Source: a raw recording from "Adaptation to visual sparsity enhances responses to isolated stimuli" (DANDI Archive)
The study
The authors image genetically targeted neurons of the motion-vision pathways in the optic lobe of living, head-fixed fruit flies by two-photon microscopy while the fly views light and dark patterns. They ask how these neurons adapt to stimulus sparsity, that is, whether contrast changes are rare and isolated or dense. The optic lobe has repeating columns; neighbouring columns serve neighbouring points of the visual field.

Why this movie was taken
It is one of many recordings across cell types, not chosen for what it shows, and may be uneventful. It shows Mi1 neurons (ON-pathway medulla cells) expressing GCaMP6f (brighter = more calcium) in a female Drosophila, 2-7 days old (+;UASGC6f;R19F01). One plane; top: fluorescence; bottom: change from each pixel's clip median (grey none, white brighter, black dimmer). The clip is one minute (0 to 59.69 s, 195 frames) starting 3.8 min into a 7 min recording; 4 raw frames averaged per frame, about 0.31 s apart at the stated 13 frames/s (the file also carries a conflicting rate of 3). Background subtracted, smoothed, fixed contrast. Stimulus identity and times, and scale, are not recorded. Speckle is photon noise; paired black and white edges may be tissue motion; faint stripes may be stray stimulus light. Orientation may be rotated or mirrored.

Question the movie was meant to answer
Does Mi1 calcium change during visual stimulation, where in the field, when, and are changes shared or local?

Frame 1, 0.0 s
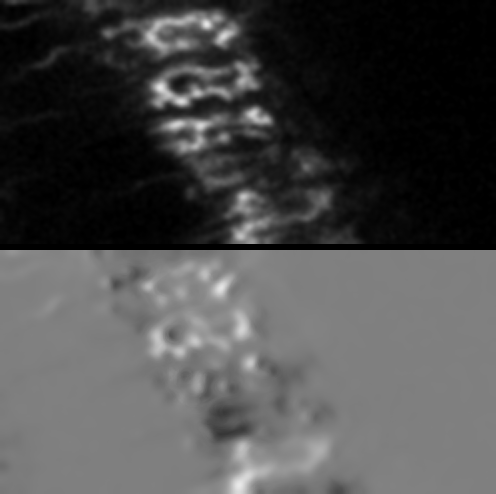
These are Mi1 neurons, about one per column of the fly's medulla. Each carries signals from the outer to the inner medulla, and its calcium enters GCaMP6f-filled arbors. From other work, light onset hyperpolarises the lamina neuron L1 and reduces its glutamate release onto Mi1, whose calcium then rises. This sign inversion needs the glutamate-gated chloride channel GluClα somewhere in the circuit, but it survives loss of the channel from Mi1 alone, so parallel routes and GABA help to shape it (PMC6845231). By "L1's inhibition" I mean this net pathway. Mi1 then excites T4, the first direction-selective cell of the ON pathway. Because neighbouring columns view neighbouring points in space, a localized contrast change should raise calcium in only a few arbors, while a wide-field change should recruit many together. The experiment probes how these responses adapt to sparse or dense changes.

Here a row of looped arbors, probably one per column, crosses the field, with thin neurites running to one side. The unlabelled interiors presumably hold other cells' processes. The plane probably cuts one terminal layer, but the layer cannot be assigned with confidence.

The columns are already in different states. The two complete loops at one end of the row and the arbor at the other end sit above their clip medians, while a dim arbor between them sits below. That favours local calcium differences over a shared rise, although the mixed light and dark edges in the third arbor may be tissue shift. One frame cannot show whether these levels are rising or falling.

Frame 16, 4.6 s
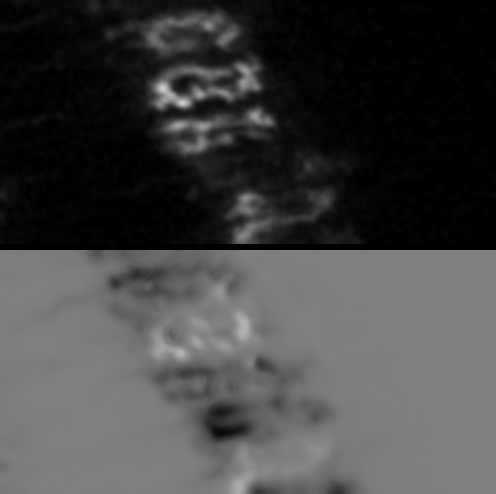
Most of these Mi1 cells lower their calcium together near the end of the interval. For more than 3 s beforehand the two loops and the end arbor hold nearly steady, while the faint arbor brightens by about half and sinks back. Between 3.7 and 4.6 s the first loop and third arbor lose about half their signal and the end arbor about a third, the faint arbor almost vanishes, and the thin neurites fade too. The second loop loses only about a sixth.

A drop this fast across several columns probably means a shared loss of drive, such as darkening over much of their visual field. L1 would then release more glutamate, inhibiting Mi1 and reducing calcium entry. The spared column may view a point that stayed bright. The arbors keep their outlines and hardly move sideways, and the second loop stays bright, so a uniform dimming artefact is unlikely, though a small focus shift could contribute.

The differences I read at 0 s in the loops and end arbor held until this drop, so some may instead reflect slow tissue drift relative to the clip median.

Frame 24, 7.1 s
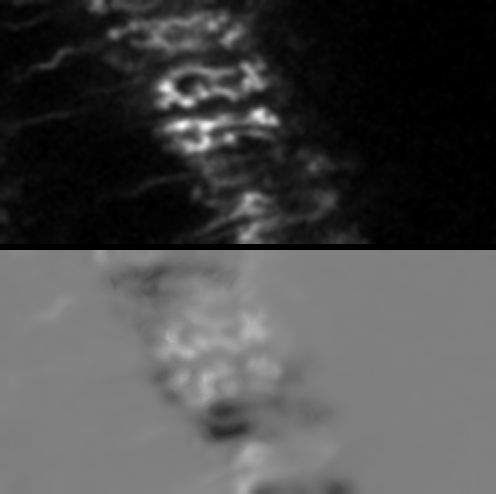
The Mi1 cells that had lost calcium together now regain it, in two phases. Until about 5.8 s they stay low, and the first loop sinks further, reaching its minimum near 5.5 s. By 6.2 s the third arbor has gained almost half again, to just under its median, with several neurites brightening, and the end arbor follows by 6.5 s. The first loop climbs more gradually, reaches its median by 6.5 s, then slips slightly. The faint arbor regains some signal but stays below median.

A rise within about 0.3 s fits renewed light reaching these columns, with L1's inhibition of Mi1 relieved. The unequal timing suggests an edge or pattern reaching columns at different moments, though stimulus timing is unknown.

The second loop, which had fallen least, ends about a fifth brighter than at 4.6 s, so its sensor was not near its ceiling and its column probably views a steadier point. The neurite beside the first loop brightens by 5.8 s, before that loop recovers. The arbors have slid away from their neurite side by then, so it may have moved into focus, or it may belong to another cell.

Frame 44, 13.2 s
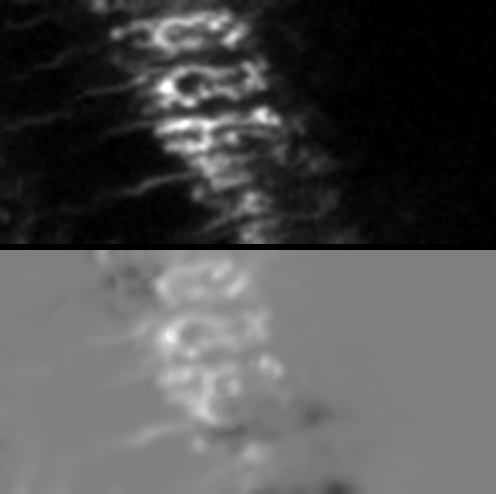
The Mi1 cells now fluctuate rapidly, each column on its own schedule, before most of them rise together. The first loop peaks near 9.5 and 11.7 s and dips below its median near 10.8 and 12.3 s. The faint arbor does the opposite, lowest at 10.2 and 11.7 s and highest at 10.8 and 12.3 s, and the end arbor peaks and sinks roughly with it. At 13.2 s the first two loops and the third arbor are all well above median, and the faint arbor rises to about its median. The end arbor instead falls by a quarter, though it stays above median, so the late rise is broad but not universal.

Alternation within about a second between columns a few points apart fits a finely patterned, changing scene, with L1's inhibition relieved at some points as it returns at others. The late rise fits brightening over several neighbouring points. The neurite leading toward the faint arbor brightens most, as if calcium rose along a cell there. However, the neurite beside the first loop and that loop's neurite-side end fade between 12.9 and 13.2 s while the loop brightens, so either a focus shift contributes or they belong to another cell.

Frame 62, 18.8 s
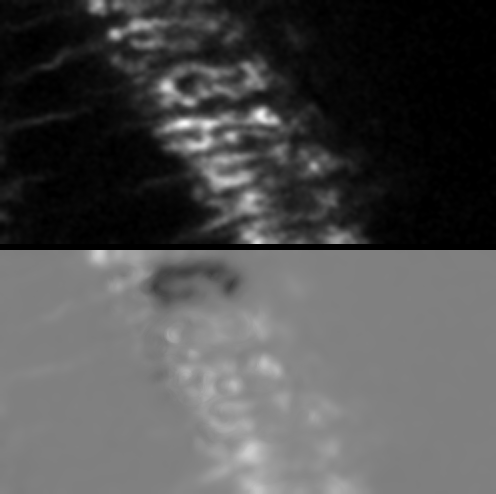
Mi1 calcium keeps changing column by column. The first loop dips at 14.2 s, reaches its highest level so far at 14.8 s, stays above median until about 16.6 s, then falls to about half its median by 18.8 s. The faint arbor rises above its median at 13.8 to 14.5 s and again at 15.4 s, drops to about half by 16.3 s, then more than doubles to stand above median from 17.8 s as the first loop falls. The end arbor dips at 16.0 s and is strong again by 18.8 s, while the second loop and third arbor stay mostly above median.

Opposite changes in cells a few columns apart fit light and dark features falling on different points of view, with L1 inhibiting some Mi1 cells while releasing others. A shared gain or arousal change would not reverse sign this way, and the steadier second loop argues against a large focus shift.

The first loop's neurite-side end brightens sharply by 15.1 s with nearby neurites, dips near 16.3 s, and is bright again as the loop darkens. It probably belongs to another Mi1 cell, which would also explain why it faded as the loop brightened at 13.2 s.

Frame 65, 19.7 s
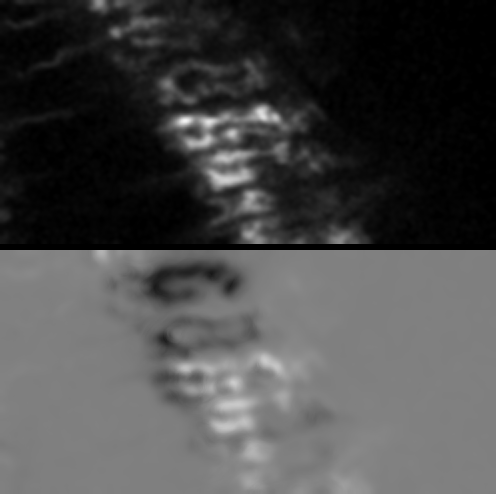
The loss of Mi1 calcium now spreads from the first loop to its neighbour. The first loop halves again to about a quarter of its median, and the second, still slightly above median at 18.8 s, is just below it by 19.1 s and at about half by 19.7 s. The end arbors also lose about a quarter but stay above median. The fourth arbor holds its high level, and the third keeps its bright core while weakening modestly.

Dimming of one neighbour after the other fits a dark edge or patch reaching adjacent points in space, with L1's glutamate inhibiting each Mi1 in turn. The second loop's gradual fall probably reflects GCaMP6f decay as calcium clears, so input may have dropped faster. Two columns cannot establish a moving edge, and the losses at the far end show that the darkening is not confined to them.

The third arbor's outer end darkens beside its bright core, so a small tissue shift probably contributes there. The first loop's outer end and several neurites now dim after the loop, weakening my assignment of that end to another Mi1 cell.

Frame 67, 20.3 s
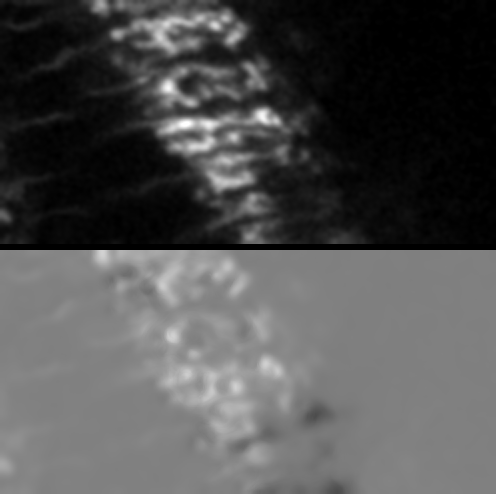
The first two loops regain Mi1 calcium within about 0.6 s, reversing the losses I just described, and the third arbor rises with them. The first loop, almost dark at 19.7 s, is approaching its median by 20.0 s and clearly above it by 20.3 s. The second recovers over the same frames, most strongly at a spot on its neurite side, and the third gains about two-fifths on its neurite side. The fourth arbor stays at its high level throughout, while arbors beyond it fade, some below their medians.

This fits brightening at the points seen by the first three columns, with L1 releasing their Mi1 cells from inhibition, while the far columns probably lose light. The loops dimmed in turn but recovered together, which weakens my idea of a dark edge travelling between them.

Neurites beside the second and third arbors roughly double or more, as if calcium rose along those cells. A patch beyond the third arbor's opposite end darkens, so a tissue or focus shift may add to the change, but it is unlikely to account for the first loop's near-complete return.

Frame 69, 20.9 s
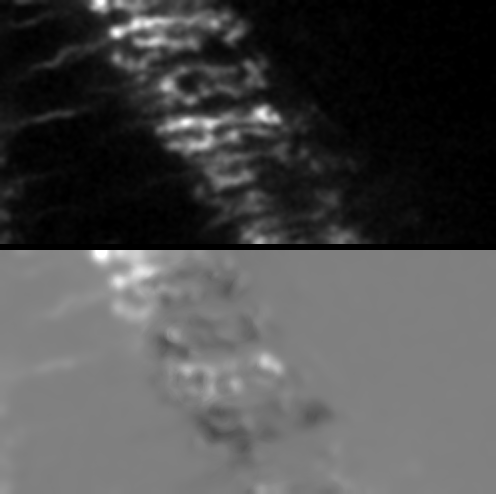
Mi1 calcium splits again across the row. The fourth arbor falls first, from above its median to below it by 20.6 s and further by 20.9 s. The nearer end arbor keeps falling, and the last one recovers only to about its median. By 20.9 s most of the first loop is near or slightly below median and the second is clearly below it. The third arbor gives up part of its gain but stays above median.

This fits light fading over most of these points of view, with L1's glutamate inhibiting their Mi1 cells to different degrees. Because the fourth arbor falls a frame or so before the second loop and the third falls least, a simple edge sweeping along the row does not fit, although a partly shared loss of drive could contribute.

The first loop's neurite-side end does the opposite: it rises by 20.6 s and keeps brightening as the rest falls, and the neurite reaching it brightens too. That revives the idea that this end belongs to another Mi1 cell, with calcium rising along its neurite and terminal. Some other neurites fade, so a uniform gain change is unlikely, though a small focus shift could add to this.

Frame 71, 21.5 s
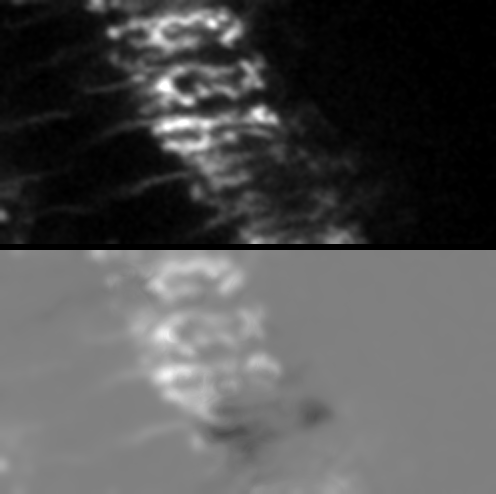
The first three Mi1 columns gain signal again, the first slightly ahead. The first loop passes its median by 21.2 s, while the second rises mainly by 21.5 s, to nearly twice its level at 20.9 s. The third arbor strengthens on its neurite side, but the fourth stays below median. Renewed light at the first columns, relieving L1's inhibition, could produce this.

The neurites make a pure calcium reading less secure. Those leading toward the second and fourth arbors brighten as the first loop's neurite and neurite-side end fade, and the fourth arbor's neurite brightens without its arbor, so it may serve a neighbouring cell. The processes visible around the first loop are arranged almost exactly as at 20.3 s, although the brain now lies a little further toward the neurite side. The same arrangement recurring at different sideways positions suggests two intermingled cells whose calcium alternates, or a change of focus, rather than sliding alone.

The loops keep their outlines while brightening throughout, so a calcium rise is likely. Movement may still exaggerate the alternation between 20.3 and 20.9 s, especially in the neurites.

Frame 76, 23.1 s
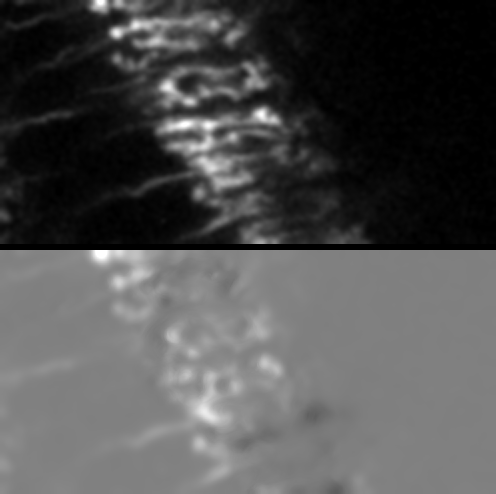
The first Mi1 loop gives up its signal gradually while the processes on its neurite side and the fourth arbor gain. The fourth arbor recovers first, rising from below its median to clearly above it by 21.8 s, before the first loop changes much. The first loop then fades from about 22.5 s to near its median at 23.1 s, and the second loop loses part of its gain.

The fourth arbor's rise within about 0.3 s fits local light relieving L1's inhibition, and the first loop's slower fall fits reduced drive plus GCaMP6f decay.

The first loop narrows as it fades while its neurite-side end and neighbouring neurites return, much as around 20.9 s. Two explanations remain: the plane swings between different processes, or two intermingled Mi1 cells take turns. The neurite leading to the third arbor stays bright and the fourth arbor's brightens with its arbor, so the change is not a simple exchange of all neurites for others, and calcium probably rose along the fourth cell.

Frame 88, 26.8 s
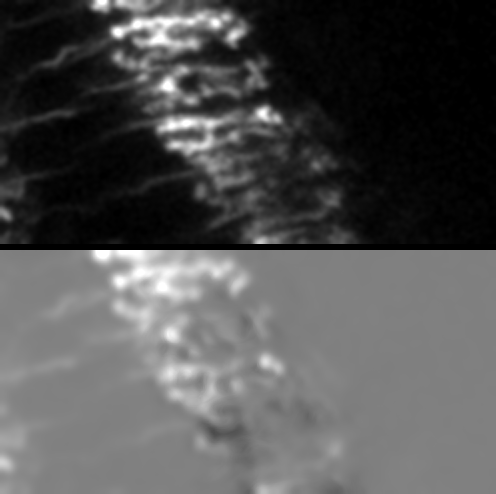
The Mi1 cells at the two ends of this stretch settle into opposite calcium states. Signal first rises in all four arbors at 23.7 s and largely falls back by 24.3 s. From 24.9 s the first loop then stays well above its median, while the fourth arbor declines: its far side falls below median, and its neurite fades by 26.8 s. The second loop sinks to about median except for a bright spot on its neurite side, and the third arbor remains raised.

A gain held for about 2 s in one column as another falls fits lasting light at the first point of view, with L1's inhibition relieved there and probably renewed at the fourth.

The first loop is now bright together with its neurite-side end and nearby neurites, which had often alternated with it. Plane swings therefore explain this rise less well than the earlier alternations, although that end still dips at 26.2 s while the loop stays bright, so some movement probably continues.

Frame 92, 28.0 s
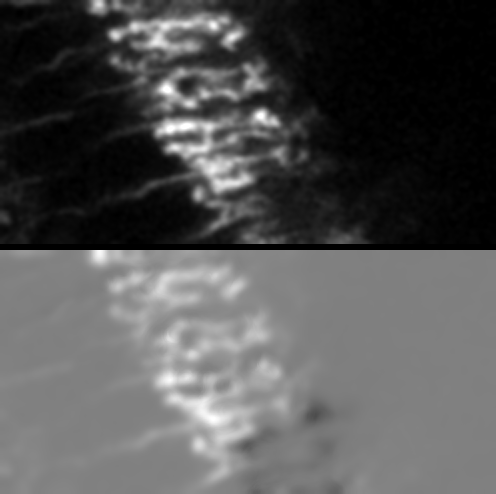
The fourth Mi1 arbor reverses its decline, so the opposite calcium states I called settled at 26.8 s were not lasting. Its signal rises by half by 27.1 s, then climbs further by 27.7 s and to about twice its starting level by 28.0 s, with its neurite brightening alongside. The second loop also rises at 27.1 to 27.4 s, slips at 27.7 s, and fills in around most of its outline at 28.0 s. The first loop weakens somewhat but stays above median. The end arbors brighten briefly at 27.1 s and then darken, their far side from 27.7 s.

Calcium rising in both arbor and neurite fits light returning at the fourth column's point, with L1's inhibition of that cell relieved. The shared brightening at 27.1 s suggests light over several points at once, before the end columns perhaps face a darker one.

Movement probably shapes the far-side losses: processes beyond the fourth arbor disappear as others appear nearer to it, and the first loop's neurite fades as the fourth's strengthens. The second loop keeps its outline while brightening, making a calcium rise there more credible.

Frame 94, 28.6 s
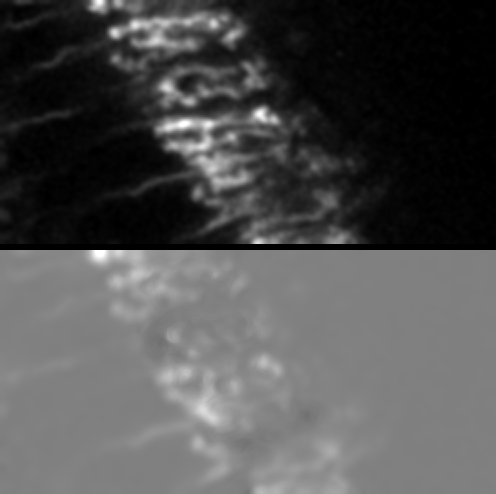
The Mi1 cells exchange activity along the row: the end arbors gain calcium as the first two loops and much of the fourth arbor lose it. The end arbors move first, from below median at 28.0 s to slightly above by 28.3 s, and higher by 28.6 s. The loops fade only modestly at first, then drop mainly between 28.3 and 28.6 s, the second to about median. The third arbor and the fourth's neurite side weaken but stay raised.

The loops keep their outlines while dimming, so a calcium fall is likely: L1's inhibition probably returns as light fades at those points, and the short-lived gain in the second loop fits a brief response clearing at about GCaMP6f's speed. Light reaching the end columns could explain their rise.

That rise is less secure, because a curved process and far-side branches emerge where little was visible before. This supports movement in the far-side losses at 28.0 s, and probably contributes again here.

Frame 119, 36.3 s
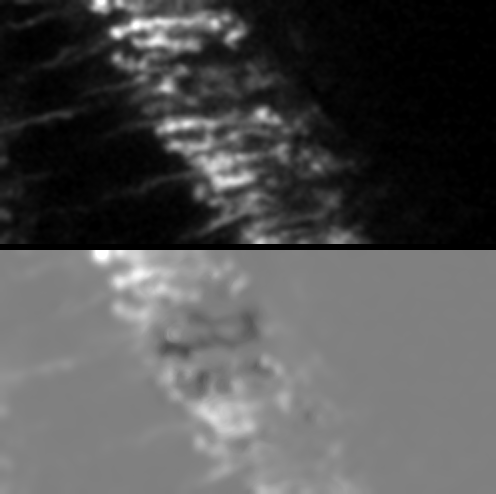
The second Mi1 loop loses and regains calcium repeatedly while the columns on either side stay active. It stands about half above its median at 29.2 s, collapses to about half of its median by 31.7 s, and returns above median at 32.6 s as most of the row brightens. It sinks again at 33.5 s, recovers by 35.4 s, and by 36.3 s has fallen to about two-thirds, losing most of its outline except a spot on its neurite side. The third arbor dips with it more weakly, with dark patches opening in it at 36.3 s. The first loop stays raised apart from a return to about median near 33.5 s. The fourth arbor stays above median through the 31.7 s trough, slips to its median near 34 s, and is strongest from 35.4 s.

A recurring dip bounded by bright neighbours fits dark features covering one or two points of view, with L1's glutamate inhibiting those Mi1 cells while others keep their drive. A shared gain change would not select the middle columns.

Some movement probably contributes: a neurite leading toward the second loop becomes clearer as the loop fades, while the fourth's neurite dims although its arbor stays strong.

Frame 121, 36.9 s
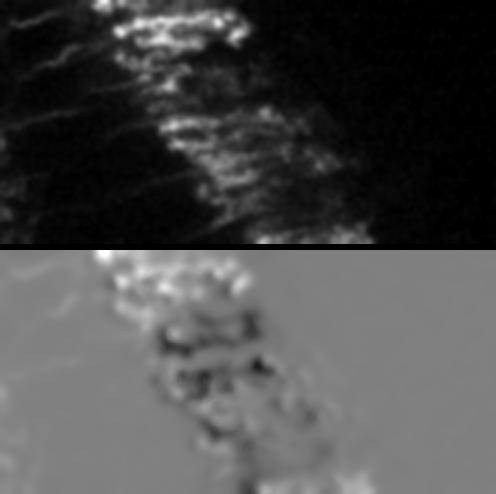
The calcium loss now takes in most of the row, with the fourth Mi1 arbor joining the middle columns. Its bright core loses almost half its signal, ending at or somewhat below its median by 36.9 s, with its neurite fading too. The third arbor's dark patches deepen, the second loop halves again to about a third of its median, and the nearer end arbor also loses about half. The first loop is the exception: it stays well above median, and a patch at the far corner of the end arbors holds its level.

Low calcium has thus extended from the second and third columns to the fourth and beyond within 0.6 s, as if a dark feature widened or moved across neighbouring points of view and L1's glutamate inhibited more Mi1 cells. The decline is compatible with GCaMP6f decay after drive drops.

The arbors also shift slightly away from their neurite side, which probably produces the dark rims along that edge, and neurites near the first loop sharpen. Sideways shift alone would not dim the fourth arbor's core, but a focus change could.

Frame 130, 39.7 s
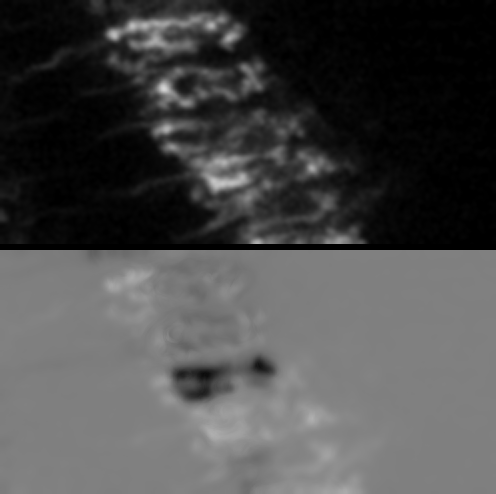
The calcium loss in the middle Mi1 cells narrows toward a single column. The second loop stays low until about 38.8 s, then its whole outline returns by 39.4 s and approaches its median. The fourth arbor sinks until about 38.2 s, then climbs above its median by 39.7 s, while its far side and the end arbors rise earlier and by more. The third arbor falls into a sustained deficit by 37.5 s that persists between these recovering neighbours. The first loop drifts down over about 2 s to near its median, leaving mainly its neurite-side end raised.

This fits light returning to the second and fourth points and releasing those Mi1 cells from L1's inhibition, while the third stays dark. Recovery on both sides argues against my suggestion at 36.9 s of a dark feature moving along the row; a dark patch that widened and then narrowed remains possible.

The brain snaps back toward the neurite side between 38.5 and 38.8 s, just before the second loop returns, so a change of plane may assist that recovery, though it would not easily spare the third's deficit. The bright patch beyond the first loop instead fades smoothly throughout, before and after the snap, so calcium loss explains it better than movement.

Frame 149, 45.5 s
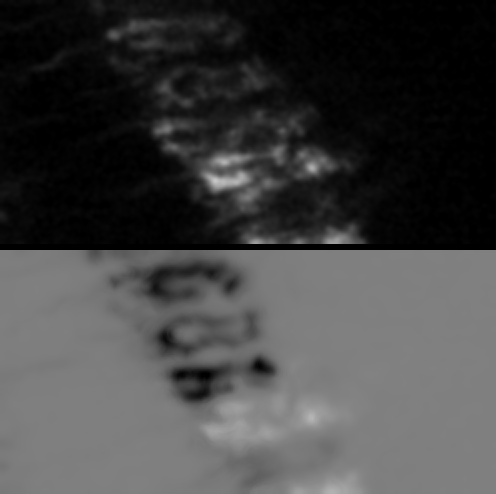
The row settles from rapid fluctuation into slow change. The Mi1 calcium loss spreads back from the third column to the second and then the first, while the fourth arbor stays active. The second loop falls well below its median by 40.6 s, and the first follows by 41.5 s. The first loop's neurite-side end and neurite stay bright until 42.5 s, then drop by 43.7 s as the loop keeps darkening to 45.5 s. Beyond the fourth arbor, the nearer end arbor also slips below median, but the last patch stays raised.

The fourth arbor's frame-to-frame fluctuation shrinks from roughly 15–20% before 36 s to about 6%, although it is still bright, so its input has probably become steady. In other work Mi1 calcium settles to a plateau within about 2 s of constant light (PMC6845231), which fits a bright column under steady light beside columns left dark.

The losses trace each loop's whole outline in place, so a calcium fall explains them better than sideways movement; slow focus drift remains possible. The first loop's decline over several seconds outlasts GCaMP6f decay, so L1's inhibition probably builds or persists. The bright fourth arbor argues against bleaching or a shared gain loss.

The second loop's recovery at 39.7 s was brief, so I dismissed a dark feature shifting along the row too readily. The neurite-side end's later fall again suggests a separate Mi1 cell.

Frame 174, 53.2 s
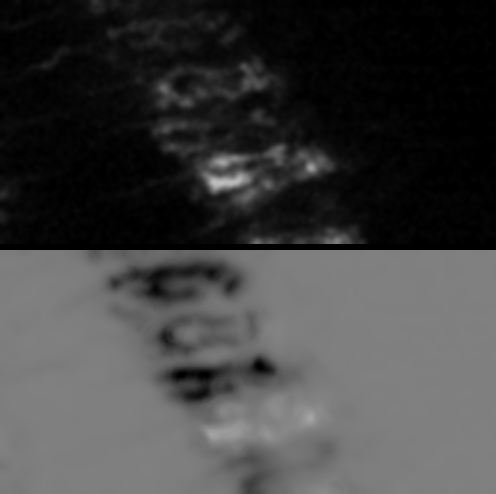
The Mi1 cells hold a divided calcium state for almost 8 s: the first three columns stay low while the fourth stays active, most strongly in its far half. The first loop sinks a little further and its neurite-side end darkens with it. The second loop recovers partly, from about a third to nearly two-thirds of its median by 47.1 s, holds there with a peak at 52.0 s, then slips to about half by 53.2 s. The fourth arbor's inner half eases to about its median. Beyond it, the last raised patch loses its gain from about 49 s, and dark processes occupy much of that end by 53.2 s.

This duration far exceeds GCaMP6f decay, so the low cells probably have persistently weak drive, as if L1's inhibition continues under lasting darkness. A high level held this long fits the plateau that Mi1 can maintain under constant light, and its slow easing could be adaptation. No brief, shared calcium transient marks a stimulus onset.

The arbors keep their positions and sharp outlines, so sideways movement and large defocus are unlikely. Small axial drift could still alter weak branches, such as those fading at the third arbor's far side.

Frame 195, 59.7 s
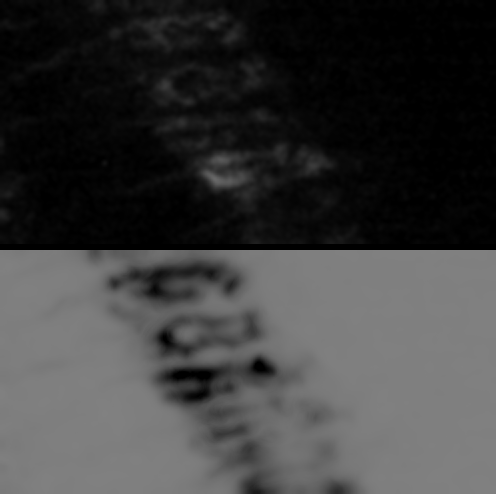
The fourth Mi1 arbor now loses the calcium it had held, so every column in the row ends the clip below its median. Its inner half, already near median, and its raised far half ease down until about 56.3 s, then both fall more steeply; the far half reaches its median near 57.5 s and is at about half of it by 59.7 s. The second loop gives up its partial recovery over the same period, and the end arbors darken further. The first loop, already low, barely changes.

The steep fall takes more than 3 s and follows a gentle decline, longer than GCaMP6f decay alone, so Mi1 drive is probably withdrawn gradually, through waning excitation, renewed inhibition or adaptation. A single abrupt darkening fits less well.

The fourth arbor fades in place with its outline sharp, which argues against sideways movement and makes defocus less likely. A slow loss of signal shared by all columns remains possible, so its earlier brightness no longer excludes one as firmly as I argued at 45.5 s.

